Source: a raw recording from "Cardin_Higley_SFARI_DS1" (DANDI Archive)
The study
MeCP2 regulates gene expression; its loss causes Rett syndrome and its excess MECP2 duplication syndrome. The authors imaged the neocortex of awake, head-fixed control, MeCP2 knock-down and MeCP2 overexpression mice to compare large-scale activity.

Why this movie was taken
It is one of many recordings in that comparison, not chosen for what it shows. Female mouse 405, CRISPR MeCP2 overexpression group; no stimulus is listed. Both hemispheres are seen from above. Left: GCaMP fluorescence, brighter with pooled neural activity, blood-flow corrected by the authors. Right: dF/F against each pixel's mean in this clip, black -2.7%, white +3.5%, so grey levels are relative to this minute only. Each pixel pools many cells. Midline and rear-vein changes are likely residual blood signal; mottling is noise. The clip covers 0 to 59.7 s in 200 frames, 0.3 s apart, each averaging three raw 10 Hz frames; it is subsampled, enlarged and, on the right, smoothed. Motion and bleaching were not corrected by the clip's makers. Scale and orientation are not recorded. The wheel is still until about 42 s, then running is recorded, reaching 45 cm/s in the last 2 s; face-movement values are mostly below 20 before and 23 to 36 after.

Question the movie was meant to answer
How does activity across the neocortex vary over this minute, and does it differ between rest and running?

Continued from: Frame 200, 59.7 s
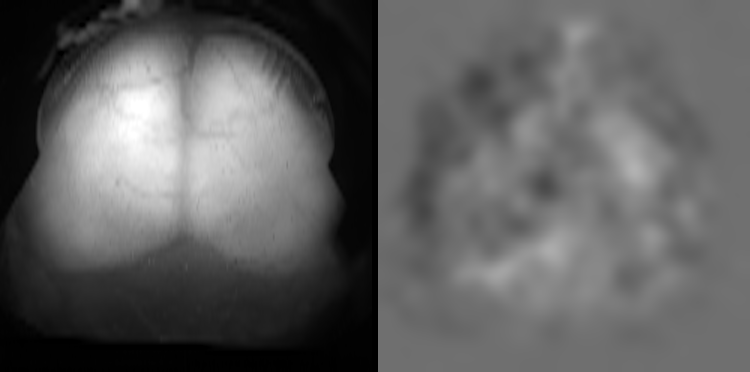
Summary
The dorsal cortex of this mouse works as a coupled sheet. Its areas share thalamic, callosal and neuromodulatory input, known from other work, and GCaMP reports their pooled calcium with a short lag. During rest (0 to about 42 s) the cortex repeatedly entered broad, bilateral lows (0.9, 3.6, 5.1 to 6.3, 10.5, 13.8, 22.5, 30.0 and 38.4 s) and recovered within seconds. Much of this shared swing moved with the rear veins (correlation about 0.9), so its neural share is uncertain. Frontal and posterior areas often separated, with frontal cortex raised alone at 16.8, 25.5 and 39.3 s and paired posterolateral cortex, probably visual, rising at 12.0 and 35.4 s. A mild rise was present by 40.8 s, before recorded forward running. The cortex then stepped up at running onset, peaking at 42.6 s and again at 44.7 and 46.5 s, with matched central patches, probably limb or trunk sensorimotor cortex, that stayed above their mean throughout running. They became unequal after about 51 s, and a one-sided strip peaked at 57.6 s. At 59.7 s one central patch dominated. Large, fast rises along the rear veins (19.8, 26.7, 32.4, 36.3, 56.4 and 59.4 s) were probably largely residual blood signal; the surface vessels held their positions, so sideways brain movement explains little.

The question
The movie answers this largely for this one mouse and minute. Activity varies at rest by several percent within seconds: most cortex is about 2% low at 0.9 s and about 1% raised at 19.8 s, though the latter includes strong vein-related signal. Running shifts the whole level: the cortex averages 0.45% below its clip mean at rest and 1.0% above it while running, and the cortical average is above zero in every running frame against about a third of resting frames. There is no slow drift through rest that would produce this step. The rise is largest in the paired central areas (about 2 to 3 percentage points) and small in frontal cortex (about 0.5), and individual areas still dip below their means while running. Another clip of this mouse, with two brief runs, shows the same central emphasis. In other mice, walking onset raises the whole cortex and somatosensory areas stay most active during steady walking (PMC10120783). Rest also produced paired central patches (20.4 s), so the pattern is not unique to running. One bout of about 18 s, and blood signal that can itself rise at running onset (PMC12119086), limit the comparison. One mouse without a control cannot show a MeCP2 effect.

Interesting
1. Central areas uncouple between hemispheres at rest (27.3 and 31.5 s) and during running (57.6 and 59.7 s); their correlation is 0.91 at rest, where shared swings inflate it, and 0.71 while running. Callosal coupling may vary, or limb use may be asymmetric. I am moderately sure of the asymmetry but not of its cause. Paw tracking, a registered atlas and callosal silencing, compared with control mice, would test this.

2. Cortex rises by 40.8 s, before recorded running and after a deep low, and at rest the two-second periods with more face movement tend to be those with higher cortical signal (correlation about 0.6). This could reflect arousal or motor preparation, but similar resting swings make chance plausible for the single onset, so confidence is low. Aligning many running onsets with face movement, pupil size and acetylcholine or noradrenaline sensors, against shuffled times, would test it.

3. Within the running bout, the faster two-second periods have lower cortical signal (correlation -0.95 over nine periods), and the fastest, at 45 cm/s, has the lowest. A fall with speed is known in other walking mice (PMC10120783), perhaps because steady stepping needs less cortical input, but clips of two other overexpressing mice show no such relation, and time since onset, gait and blood volume also change. Confidence is low. Many bouts, with a calcium-insensitive fluorophore control, would separate speed from time and from vascular signal.

